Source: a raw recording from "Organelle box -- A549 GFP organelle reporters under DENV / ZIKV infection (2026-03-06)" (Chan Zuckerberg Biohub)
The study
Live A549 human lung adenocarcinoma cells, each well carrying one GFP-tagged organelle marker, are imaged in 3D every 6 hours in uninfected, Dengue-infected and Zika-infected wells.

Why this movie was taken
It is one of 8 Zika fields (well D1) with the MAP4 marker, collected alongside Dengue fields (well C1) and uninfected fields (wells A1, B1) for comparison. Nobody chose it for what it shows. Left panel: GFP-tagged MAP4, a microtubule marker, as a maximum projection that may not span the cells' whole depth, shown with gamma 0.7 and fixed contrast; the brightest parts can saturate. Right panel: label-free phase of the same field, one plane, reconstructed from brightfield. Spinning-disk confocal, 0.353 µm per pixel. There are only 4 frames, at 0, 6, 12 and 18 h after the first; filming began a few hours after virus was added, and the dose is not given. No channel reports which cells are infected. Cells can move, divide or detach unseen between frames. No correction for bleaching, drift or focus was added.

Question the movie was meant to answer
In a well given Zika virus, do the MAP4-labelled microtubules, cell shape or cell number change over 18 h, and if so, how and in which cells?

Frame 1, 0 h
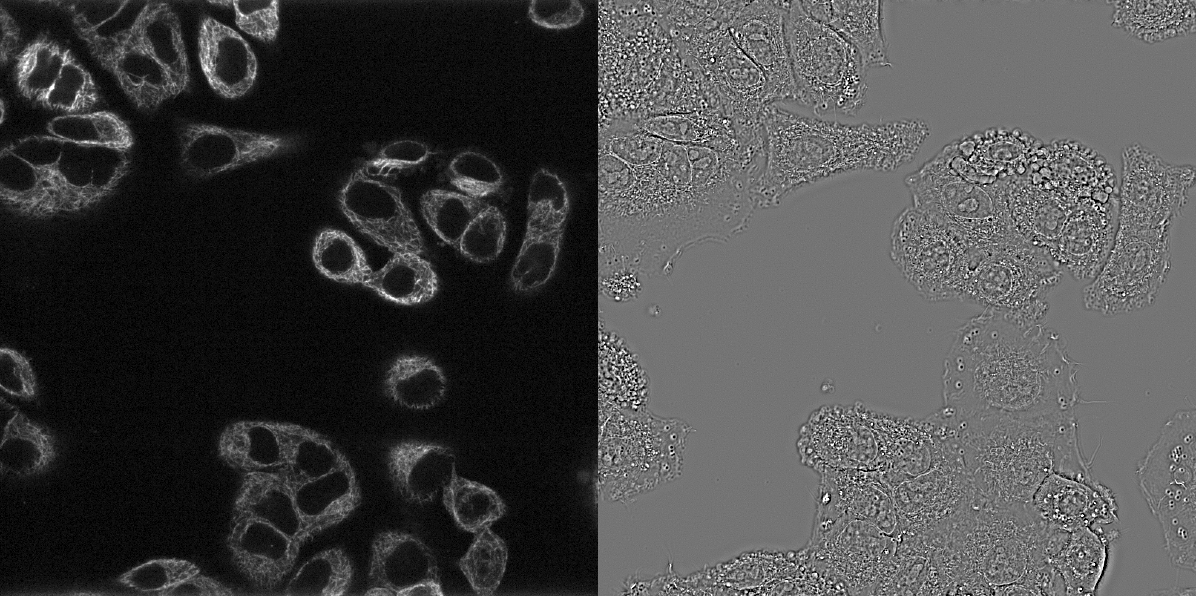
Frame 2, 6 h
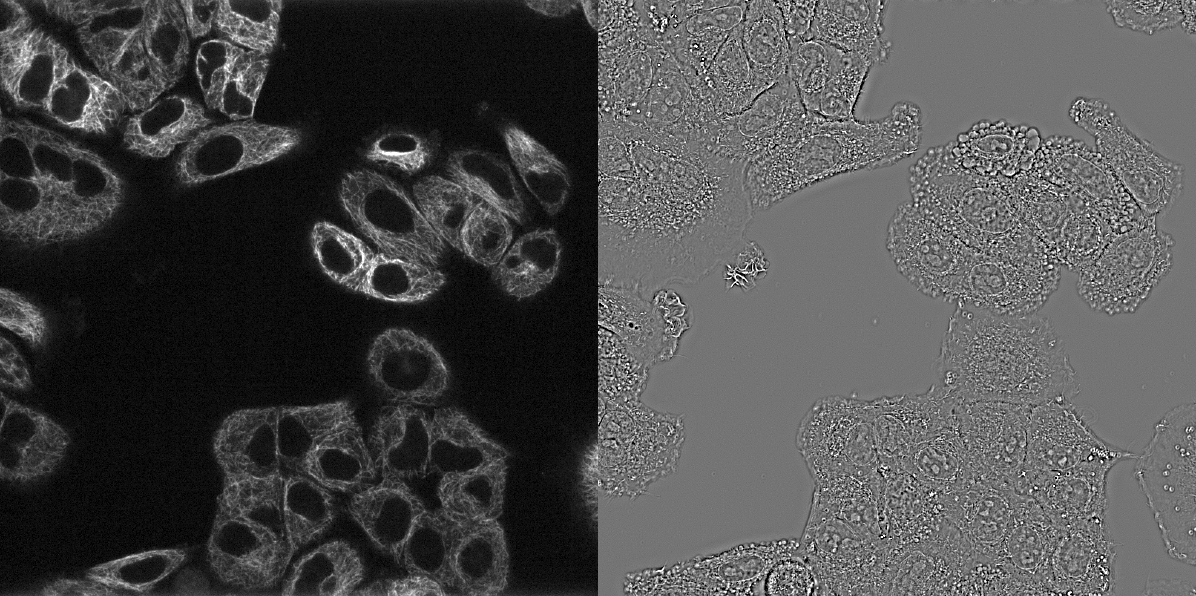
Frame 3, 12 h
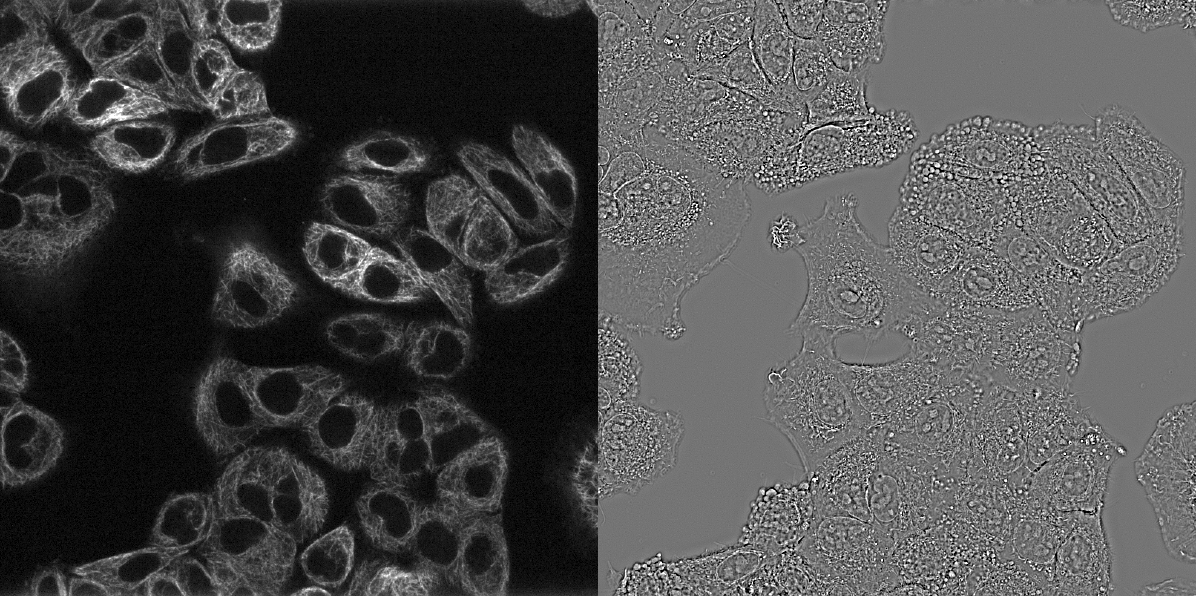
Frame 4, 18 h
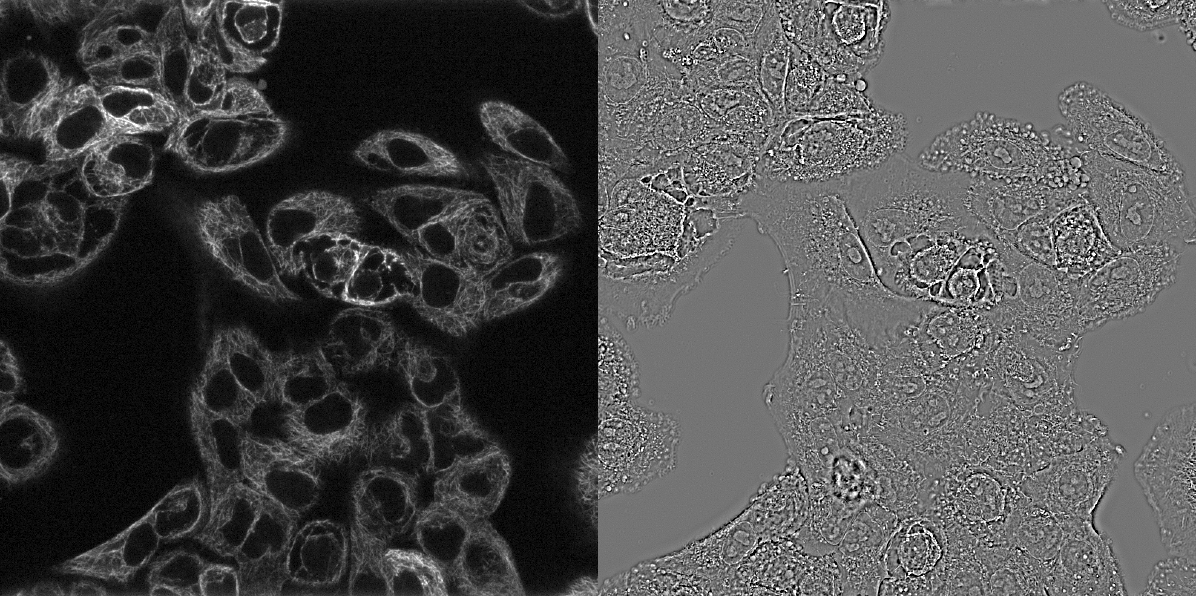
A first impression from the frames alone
A probable single cell builds a rounded MAP4 mass that progressively dents its nucleus. The cell in this place has a nearly oval nucleus and an even network at 6 h, a dense MAP4 mass flattening one side of the nucleus at 12 h, and a globular reticular mass bending the nucleus into a crescent at 18 h, as the cell outline becomes rounder. The stepwise growth in one position is more informative than indented nuclei alone, which uninfected wells also contain. In A549 cells Zika is known to gather replication vesicles beside the nucleus in a microtubule cage (PMC13288479). An enlarged centrosomal microtubule array or Golgi region is an alternative. Identity over the 6 h gaps is probable, not proven.

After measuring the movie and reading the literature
Microtubule mass beside a dented nucleus, Zika well
In a well given Zika virus, one cell (probably the same one throughout) gathers its microtubules into a rounded clump beside a dented nucleus between 6 and 18 hours; similar clumps were scored in 19 of 26 Zika image tiles and 1 of 24 uninfected tiles, which fits a virus factory already described in fixed cells, but nothing here shows which cells are infected.

Flaviviruses gather remodelled endoplasmic reticulum into a compartment beside the nucleus. The first reader proposed that one cell in this Zika-well movie shows such a structure being built and progressively denting its nucleus. The tests that would decide this (viral, ER, Golgi or centrosome label, another Zika well, finer sampling) cannot be run here, and the claim of steady deepening did not hold.

What is seen, in one probable cell: an oval nucleus and broad MAP4 network at 6 h, a dense wedge on a slanting nuclear face at 12 h, and a round reticular body in a notch at 18 h, within a thin rim and dark gaps. Phase shows a granular patch there. The dent measures about 0.6-0.8, 0.9-1.3 and 0.9-1.6 µm at 6, 12 and 18 h, so the last step is within threshold uncertainty, and solidity does not fall steadily. The mass stands out more, 1.18 then 1.45 times the remaining cytoplasm, because the rest dims more; the mass itself dims. The likely precursor at 0 h already has a flat-ended nucleus against a bounded, dimmer pad, and an uninfected cell shows a similar pad that later loosens. Maximum projection could place microtubules over the nucleus and exaggerate the notch.

The look is shared. I scored a rounded, bounded mass in 19 of 26 Zika tiles at 18 h (11 of 15 without this movie), 1 of 24 uninfected and 2 of 16 Dengue; 10/23 against 2/20 at 12 h; 3/14 against 1/12 at 0 h, an order that reverses if partial scores are added. By eye, 3 of 9 followed cells in another group of this movie gained such a body, against 0 of 7 in an uninfected group. One unblinded scorer, non-independent tiles and a single Zika well limit this. Nuclear dents alone are not informative: uninfected cells have them, and an imperfect automatic shape score did not separate wells.

The best explanation is a maturing Zika viroplasm with its microtubule cage (inference, about 65%). An ordinary centrosome or Golgi array is the chief rival; stress condensation may contribute. The nearest paper, in astrocytoma cells, already reports the compartment, microtubules around and inside it, a bean-shaped nucleus, and a rise from 23% to 79% of infected cells between 12 and 24 h (PMC8699624). One-sided clustering with a microtubule cage is reported for A549 cells (PMC13288479), and live compartment growth has been followed with an ER marker (PMC10754076). The record reports none of this. What is left as new is a MAP4 view of one probable living cell: an illustration of a known effect.

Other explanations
1. Ordinary centrosome/Golgi-side microtubule array indenting the nucleus (about 18%). FOR: uninfected cells show bright foci in nuclear dents and a bounded pad at 0 h; a followed Zika-well cell has a bright focus at its nucleus at 6 h before its body at 18 h; automatic scores at 18 h give solidity <0.9 in 0.31-0.47 of Zika, 0.32 and 0.16 of uninfected and 0.46 of Dengue holes. AGAINST: the rounded body with cleared surround was scored in 1/24 uninfected tiles at 18 h. The automatic score is a weak null: it took gaps and vacuoles as nuclei and missed the target nucleus at 18 h.
2. Rounding, vacuolation or stress condensing the cytoplasm (about 12% alone; likely a contributor). FOR: thin rim and dark gaps, an emptied multinucleated neighbour, and a bright pair that collapses at 18 h. AGAINST: one-sided clustering with phase granules.
3. Projection overlap or focus change as the whole cause (about 5%). A maximum projection can lay microtubules above or below the nucleus over it and fake a notch; the phase patch on the same side argues against this only in part. Saturation is excluded. There is no averaging.
4. Cell swap between frames (separate risk, about 15% for at least one link): it would spoil the single-cell history, not the 18 h structure.

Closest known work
Nearest: PMC8699624 (opened, passages), Zika in SNB19 astrocytoma cells. Same: single juxtanuclear compartment, microtubule cage and core cluster, concave bean-shaped nucleus, rise between 12 and 24 h, Dengue slower. Differs: viral and ER markers, other cell line, populations at time points; its live imaging is of EB3 comets at 24 h, not one cell over hours. Left as new: only a MAP4 view of a probable single living A549 cell.
PMC13288479 (opened): A549 and neural progenitors, West Nile and Zika; replication vesicles cluster at the MTOC on one side of the nucleus, vimentin cage around them and microtubule cage around vesicles plus nucleus. Same cell line; fixed cells; no MAP4.
PMC13517270 (opened, passages): NS3 alone builds a similar compartment with microtubules at its surface; repeats the 92% cage figure.
PMC10766649 (opened, passages): Zika gives a perinuclear tubulin cage that depends on SUN2.
PMC10754076 (opened, passages): live imaging of Zika compartments growing, merging and converging at the nucleus, with movement independent of microtubules. Follows ER, not MAP4 or nuclear shape.
PMC11891074 (abstract only): review of cytoskeletal cages around viral factories.

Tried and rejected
Automatic dark-hole nuclear segmentation across six movies: no Zika-specific separation, but it captured gaps and vacuoles and missed the target nucleus at 18 h, so it is neither support nor a sound null. Distance-transform depth leaked into background at 6 h and was replaced by convexity-defect depth. The idea that the mass grows by gaining MAP4 brightness was rejected: it dims from 12 to 18 h. Steady deepening from 12 to 18 h was not supported. Saturation was rejected as a cause.

